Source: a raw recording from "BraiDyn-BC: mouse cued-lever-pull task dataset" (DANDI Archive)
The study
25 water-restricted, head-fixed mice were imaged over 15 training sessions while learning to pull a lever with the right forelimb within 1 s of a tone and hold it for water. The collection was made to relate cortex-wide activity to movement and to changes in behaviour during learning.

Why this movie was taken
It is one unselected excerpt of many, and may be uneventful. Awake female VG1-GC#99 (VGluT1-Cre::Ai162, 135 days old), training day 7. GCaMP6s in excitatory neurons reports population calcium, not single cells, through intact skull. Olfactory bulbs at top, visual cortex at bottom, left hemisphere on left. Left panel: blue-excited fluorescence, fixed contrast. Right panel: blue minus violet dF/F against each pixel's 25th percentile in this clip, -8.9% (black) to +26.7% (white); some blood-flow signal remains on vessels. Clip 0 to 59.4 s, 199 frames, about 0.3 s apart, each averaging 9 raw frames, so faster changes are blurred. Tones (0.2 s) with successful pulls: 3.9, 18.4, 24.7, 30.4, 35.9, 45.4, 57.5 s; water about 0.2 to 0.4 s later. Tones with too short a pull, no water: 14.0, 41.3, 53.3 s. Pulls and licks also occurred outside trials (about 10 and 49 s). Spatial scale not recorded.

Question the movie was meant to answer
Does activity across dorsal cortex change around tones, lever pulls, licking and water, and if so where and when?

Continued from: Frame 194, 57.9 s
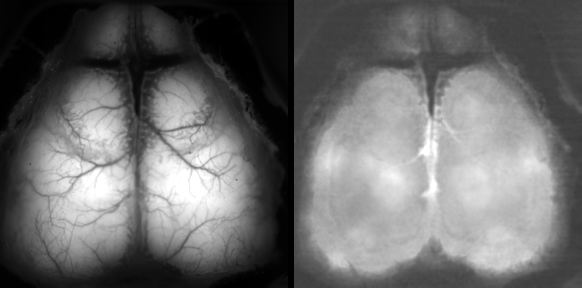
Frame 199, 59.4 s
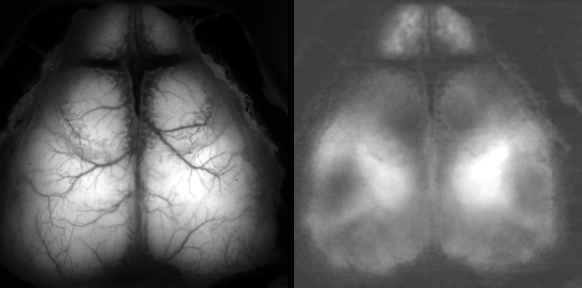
Excitatory activity enters its seventh rewarded frontal-to-sensory sequence, and the clip ends with the sensory phase still running. By 58.2 s medial frontal cortex is dimming while paired, probably hindlimb or trunk, patches surge to the top of the display range. Lateral, probably mouth, cortex peaks at 58.5 s, strongest on the left, then fades by 59.4 s as the whisker islands sink, again deepest on the left. The lever is held and the tongue touches the spout until 58.7–58.8 s, so pulling, licking and bracing, with little whisking, would fit.

The right body patch eases slightly at 58.8 s and then brightens again by 59.4 s, extending anterolaterally into probable forelimb cortex, while its left partner goes on fading. A further pull is recorded at 59.1 s, after the last tongue contact, so neurons there are probably firing anew with limb or body movement, perhaps left-limb bracing or a posture shift. This right dominance argues against reading the slight left lead at 57.9 s simply as right-body feedback.

The midline flash disappears as this patch strengthens, so that artefact cannot explain it. The olfactory bulbs brighten steadily as frontal and visual cortex fade, consistent with sniffing or residual blood signal.

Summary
Excitatory neurons across dorsal cortex moved through recurring, largely bilateral states. Callosal links probably contribute to such symmetry [PMC6510533], with shared arousal and two-sided movement, while GCaMP6s smooths each burst. When the body was still, medial frontal and lateral whisker populations often became active together, before about half of the tones (14.0, 18.4, 24.7, 57.5 s) but also in uncued bouts (12.9, 29.1 s). Anterolateral frontal cortex fired separately, just before some trials (24.6, 41.1 s) and without any pull or lick (1.5, 54.9 s). Around tones and pulls, activity became nearly cortex-wide (14.4, 24.9, 41.7, 57.9 s). It then passed to lateral, probably mouth or forelimb, cortex and to paired, probably hindlimb or trunk, cortex, as whisker cortex quieted. This sensory phase followed all seven rewarded pulls. It usually ended within about a second of the last pull, in a collapse deepest in frontal cortex (27.3, 33.6, 39.9, 50.7 s), probably as movement and arousal waned, perhaps deepened by blood signal.

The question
Partly. Activity clearly changes around trials: frontal areas often rise before the tone, nearly all cortex jumps as the pull starts, mouth and body areas dominate about 1–3 s later (5.7, 26.4, 37.5, 59.4 s), and frontal cortex then falls low. Movement is the likelier driver than cue or reward. Across 2 s bins, mouth, hindlimb or trunk and visual signals tracked the body-movement sensor (r about 0.8), whereas medial frontal signal did not. Uncued pulls (7.2, 10.8, 49.8 s) and an unrewarded pull with licking (42.3 s) evoked the sensory phase, while two short pulls without tongue contact (14.0, 53.3 s) gave only brief responses. In a resting recording of this mouse before training, body movement without lever or tongue contact produced the same phase. Tone, pull, licking and water still overlap too closely to apportion, and near symmetry hides any specific right-forelimb signal. Midline flashes 0.2–0.4 s after many pull onsets, cued or not, show that blood or brain motion may inflate the onsets. One session cannot address learning.

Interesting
1. Whisker cortex is active with medial frontal cortex before many cues (18.0 s) but becomes an island of low activity within the mouth and body band (59.4 s). Whisker-pad stimulation under anaesthesia activates matching patches in this mouse, and the active pattern also appears at rest before training, so it is not specific to waiting for the cue. The mouse may switch between a still, whisking state and a moving, licking one, or active areas may inhibit whisker cortex. The pattern is well supported, its cause uncertain. Whisker and tongue video, whisker trimming and interneuron imaging would test this.

2. Probable visual cortex outlasts the frontal collapse and sometimes rebounds by a few percent (15.3, 40.2 s; barely at 27.3 s), with or without water. A light flash under anaesthesia supports its identity. Changed gaze, arousal or released inhibition could explain it. Moderately sure it is distinct, though small; pupil and eye tracking, and recording in darkness, would test it.

3. The olfactory bulbs brighten late in trials, trailing hindlimb or trunk cortex by about 0.6 s, and can stay bright while frontal cortex falls (27.3 s). They also follow movement at rest, so drinking is not required. Mitral and tufted cells may respond to sniffing, but these bulbs hold few of the neurons the cortical signal represents and residual blood signal is a serious alternative, so confidence is low. Respiration recording and a calcium-insensitive GFP control would help.

